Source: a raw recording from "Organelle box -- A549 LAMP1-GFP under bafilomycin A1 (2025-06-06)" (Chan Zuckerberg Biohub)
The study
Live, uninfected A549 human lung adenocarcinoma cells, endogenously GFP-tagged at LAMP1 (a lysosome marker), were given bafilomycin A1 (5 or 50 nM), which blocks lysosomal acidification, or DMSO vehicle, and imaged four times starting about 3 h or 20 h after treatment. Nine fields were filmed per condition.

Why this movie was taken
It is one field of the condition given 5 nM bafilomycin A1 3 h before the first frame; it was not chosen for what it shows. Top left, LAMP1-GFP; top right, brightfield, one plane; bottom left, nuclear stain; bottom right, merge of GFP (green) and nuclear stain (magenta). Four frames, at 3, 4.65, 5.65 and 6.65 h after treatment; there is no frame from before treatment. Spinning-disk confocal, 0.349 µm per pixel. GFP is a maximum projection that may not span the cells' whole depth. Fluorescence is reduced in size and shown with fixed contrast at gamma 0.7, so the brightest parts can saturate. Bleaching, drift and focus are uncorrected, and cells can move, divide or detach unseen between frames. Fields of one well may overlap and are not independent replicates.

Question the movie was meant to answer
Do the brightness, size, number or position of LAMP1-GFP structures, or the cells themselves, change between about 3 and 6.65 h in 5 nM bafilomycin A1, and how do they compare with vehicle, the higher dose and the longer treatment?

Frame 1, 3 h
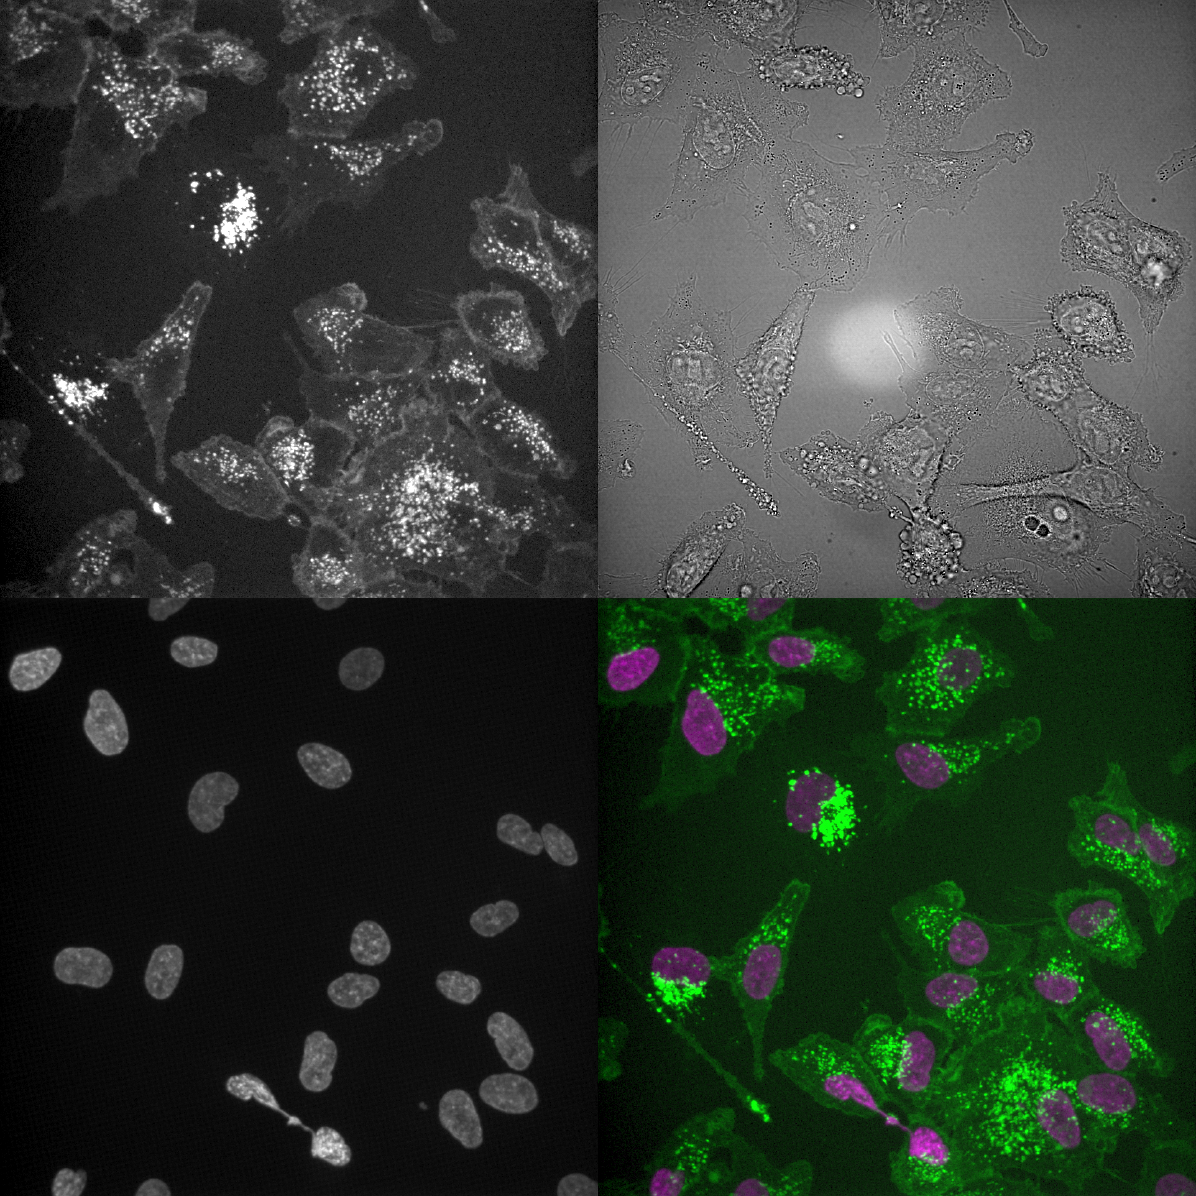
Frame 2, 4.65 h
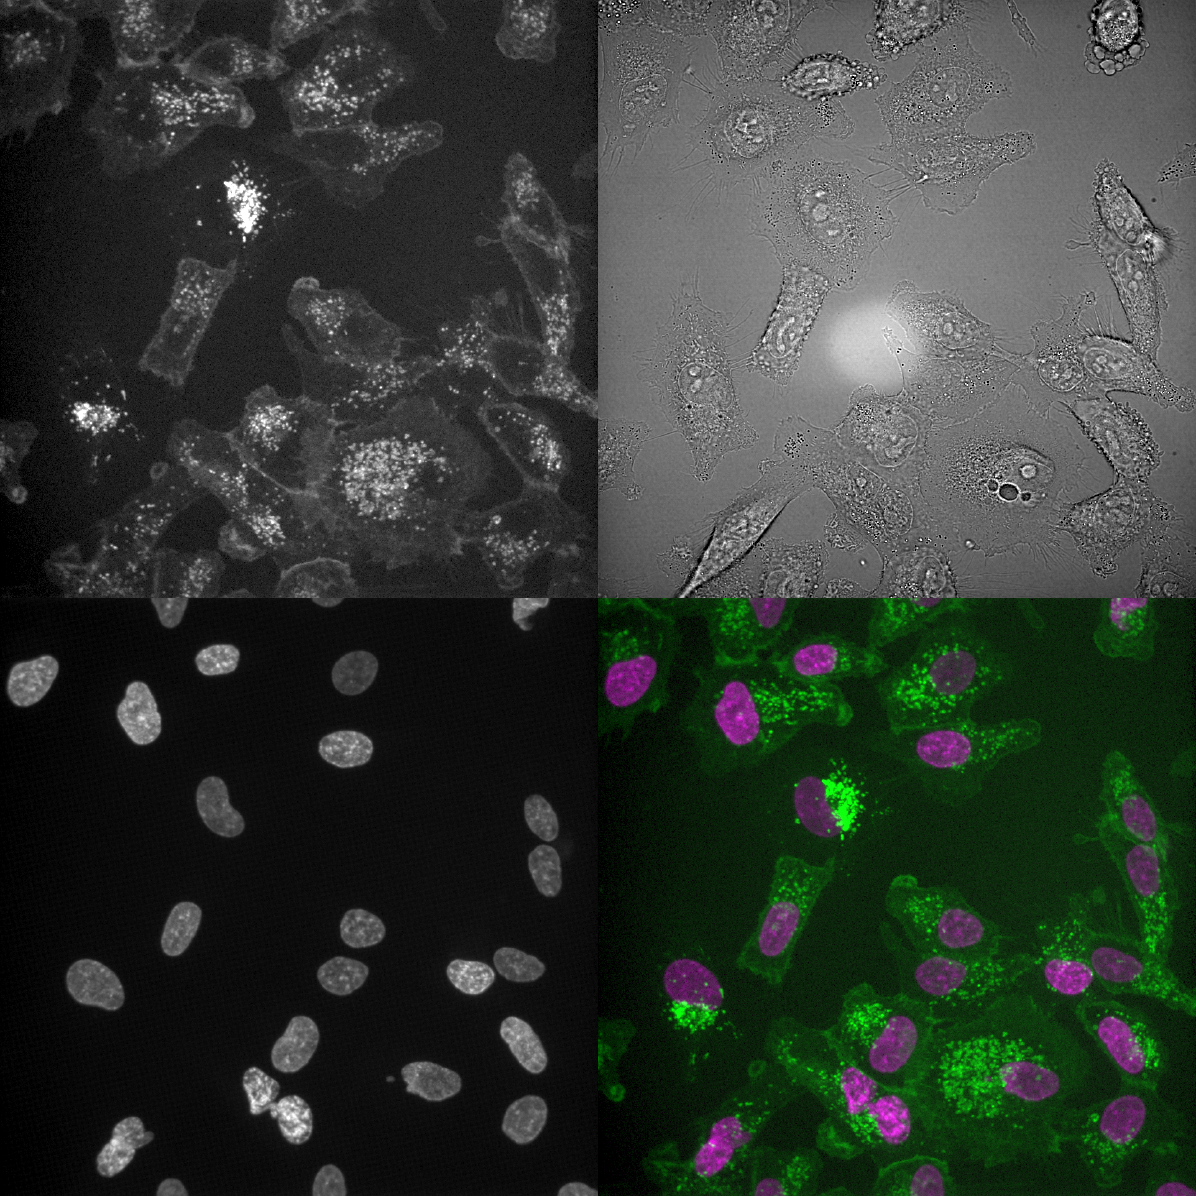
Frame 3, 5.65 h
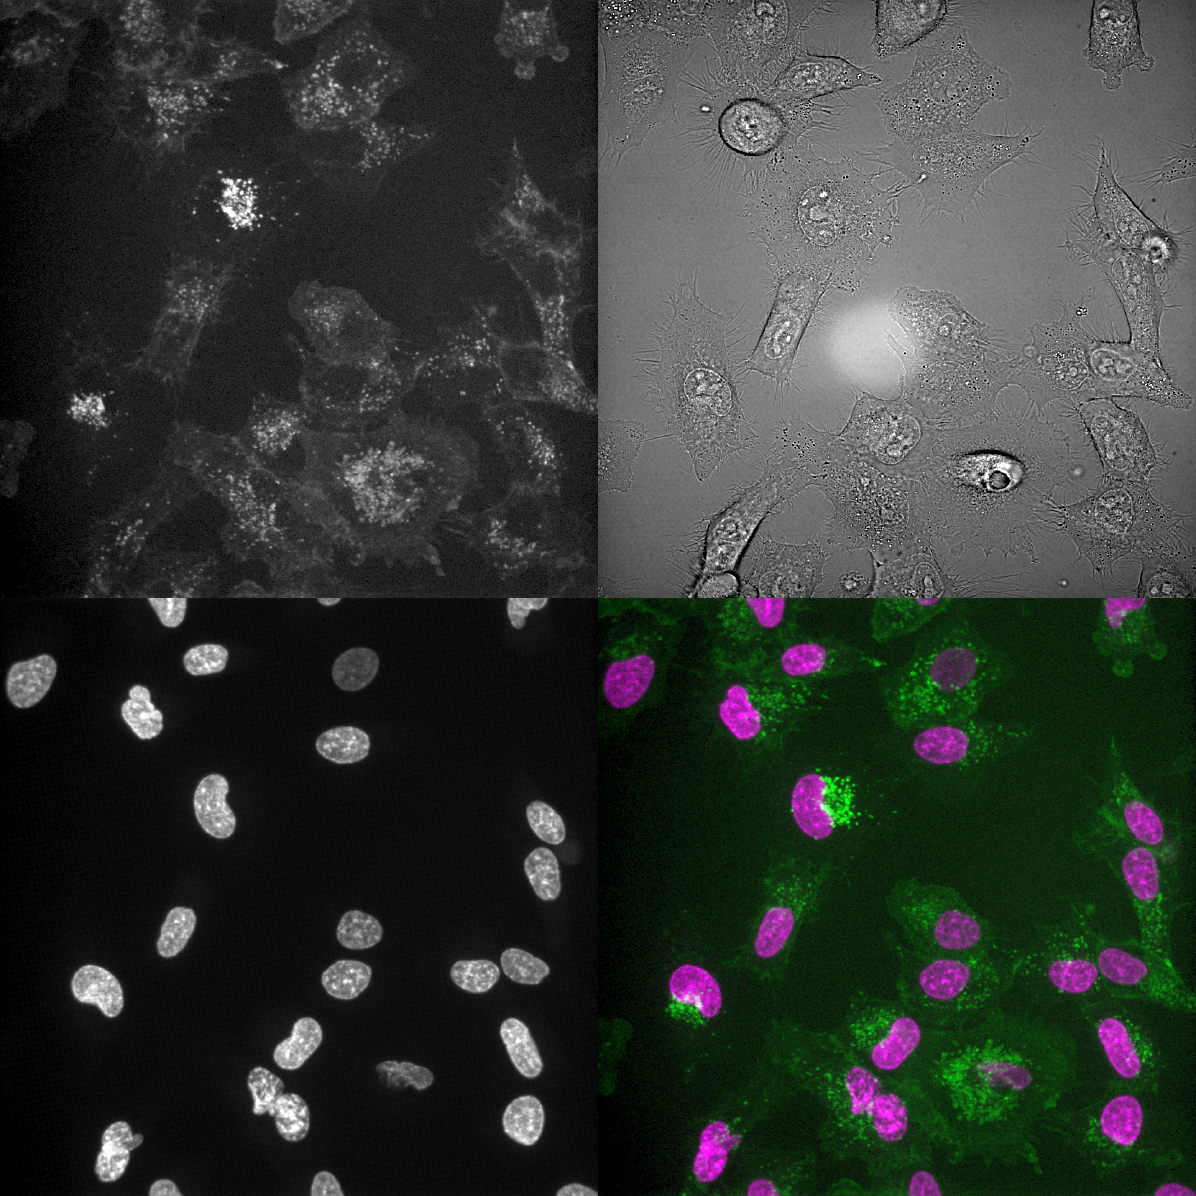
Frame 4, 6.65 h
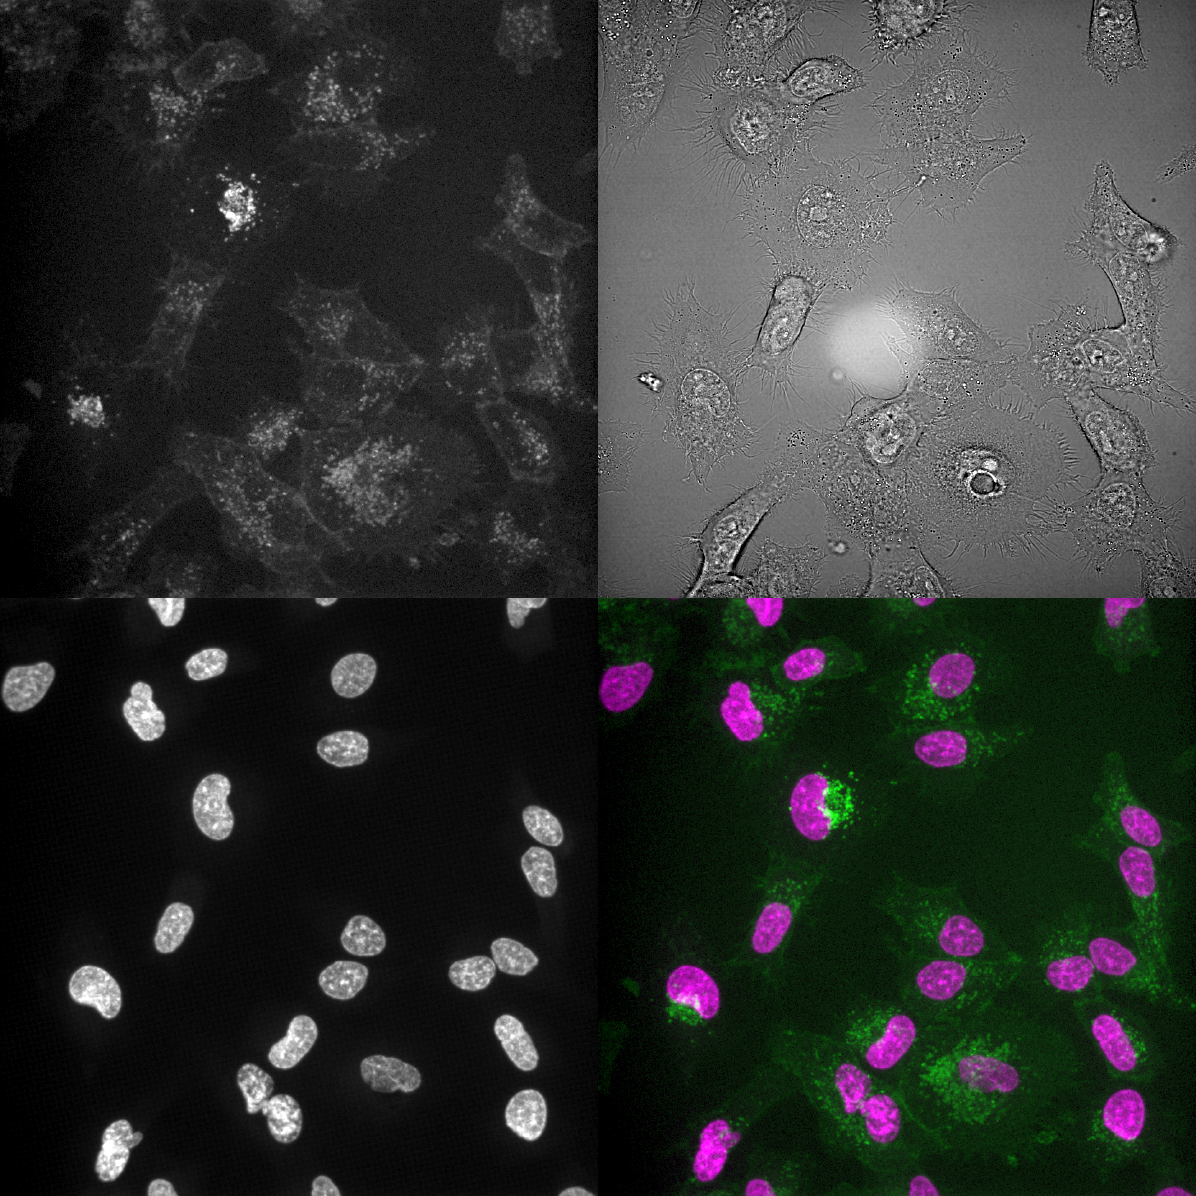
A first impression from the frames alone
A chromatin-bridged pair draws back together, apparently as one binucleate cell with a merged lysosome array. At 3 h two coarse chromatin masses in two blebbing bodies are joined by a thin DNA strand. By 4.65 h the masses are side by side and lobed, with a small knot between them. By 5.65 h they share one spread cytoplasm, and two lysosome clusters have become one band that persists at 6.65 h. Unresolved chromatin bridges are known to end in furrow regression. Merging of two lysosome arrays after failed cytokinesis, probably following merged centrosome and microtubule arrays, is rarely followed and could serve as a readout of shared cytoplasm. Fusion of the cytoplasm and any link to bafilomycin are inference.

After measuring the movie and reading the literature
DNA-tethered sister cells draw back together
In one pair of daughter cells still tied by a strand of DNA, the two nuclei were drawn back side by side within 1.65 hours and their lysosomes came to lie in one group, probably one more case of a known kind of division failure, although it was not tested whether the two cells had truly become one or whether the drug played any part.

Untested first: whether the two cells share one cytoplasm. That needs a membrane marker or photobleaching of a cytoplasmic dye, and neither can be had from these data. The claims below rest on 1 bridged pair in 6 movies.

When sister chromosomes fail to separate, DNA can stay trapped in the canal between daughter cells. The cells may hold the canal open, snap the DNA, or let the canal collapse and become one cell with two nuclei. This pair probably did the last (about 65%).

What is seen. At 3 h two blebbing bodies are joined by a thin tube with a DNA strand, its central bead inside a LAMP1-positive ring. The nuclei are 31 µm apart, then 15, 12.5 and 14 µm; the approach falls in an unfilmed 1.65 h. They remain side by side and lobed. The lysosomes begin as two clusters 47-54 µm apart and end as one group. Compared automatically with all other close nuclei, the pair's lysosomes are unusually continuous at 4.65 h (2 of 21 others as high) and 5.65 h (4 of 22), but not at 6.65 h (9 of 24). At 4.65 h no LAMP1-lined border runs between the nuclei, while the pair's border with its neighbour is clear.

What goes against it. A border is also unclear in 3 of 12 other close pairs, and one of those has fully continuous lysosomes although it looked like two cells at 3 h. By 6.65 h the line score is higher in the pair (0.41) than at the real neighbour border (0.26). The hand-outlined measure suggested gradual merging; the automatic one did not, so I dropped that.

Could the display have produced it? Not the approach, which shows in three channels. But the absence of a border could come from the maximum projection, which hides slanted or overlapping membranes, from reduced resolution, or later from fading GFP (99th percentile 204 to 108). One lysosome group could likewise be two overlapped in projection.

Repeats and drug. 0 of 5 other movies show such a pair. Binucleate cells with one array occur in 2 of 5, one of them vehicle. Concanamycin A, a related drug, raises anaphase bridges in U2OS cells (PMC6957743), but one event says nothing about bafilomycin here.

Literature. No paper comes with the record. Nearest is PMC8699595, with PMC12217976: bridges can end in regression and binucleate cells. PMC12528419 adds tension on bridged nuclei. What is left as new is the lysosome view of one pair, and it is not yet a specific sign of shared cytoplasm. Merged centrosomes or microtubules are untested.

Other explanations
1. Two sisters still bounded by membrane, drawn or crawled together and overlapping, canal intact or healed. About 30%. For: unseen 1.65 h gap; nuclei joined by bridges are under tension (PMC12528419); a maximum projection hides slanted or overlapping membranes; 3 of 12 other close pairs lack a clear border. Against: no border at 4.65 h, shared lysosome group, no separation by 6.65 h.
2. Bridge already broken and the cells merely abut (about 4%). Against: lobed, beaded facing ends after the move.
3. Drift, segmentation or dye artefact in the approach itself (about 1%). Seen in DNA, GFP and brightfield; neighbours stay in place.
4. Cause of the bridge, a separate question: spontaneous error or V-ATPase inhibition. Concanamycin A raised anaphase bridges in U2OS (PMC6957743). Here fragmented nuclei and a binucleate cell occur in DMSO; 1 bridge in 3 fields at 5 nM and 0 in 2 DMSO fields gives no rate.

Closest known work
Nearest: PMC8699595 (passages read), a review: chromatin bridges can end in furrow regression and tetraploid cells, and canal destabilisation (MsrB2 loss) raises binucleation. Same: bridge to binucleate. Differs: no lysosome arrays in the passages. What is left as new is only the LAMP1 view of one such pair.
PMC12217976 (passages read): furrow regression with binucleate progeny as one of two outcomes of a persistent bridge; BLM loss under replication stress. Different cause and markers.
PMC12528419 (passages read): nuclei joined by bridges are under tension; actin patches vanish after regression. Fits drawing together; no lysosome arrays in the passages.
PMC8160109 (passages read): review; failure to keep the canal gives binucleate cells.
PMC13743039 (passages read): C. elegans lem-3 mutants; bridges give binucleate syncytia with thorough mixing of cytoplasm. Different organism, stable canals.
PMC6957743 (passages read): concanamycin A raises anaphase bridges in U2OS; polynucleated cells in CTSB-deficient clones. Fate of a bridged pair and lysosome pooling not shown in the passages.
PMC8909281 (not opened, abstract opening only): lysosome changes in mitosis. PMC554097 (not opened, abstract opening only): binucleate cells after failed division.

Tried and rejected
Line-contrast test for a membrane between nuclei: first version failed its positive control (abutting cells 1.19); the revised one separates cases only at 4.65 h and is fooled by lysosomes (DMSO binucleate cell 0.52-0.72). One-sided lysosome profile missed the left cell's cluster. The hand-outlined valley measure suggested gradual merging; the automatic version did not, so that claim is dropped. The automatic version is itself imperfect: it over-splits some nuclei, gives high scores in frame 1, and the 50 nM binucleate cell scores only 0.43. Integrated DNA signal for ploidy was not used: dye brightness more than doubles. Bridge counts per condition: too few fields.

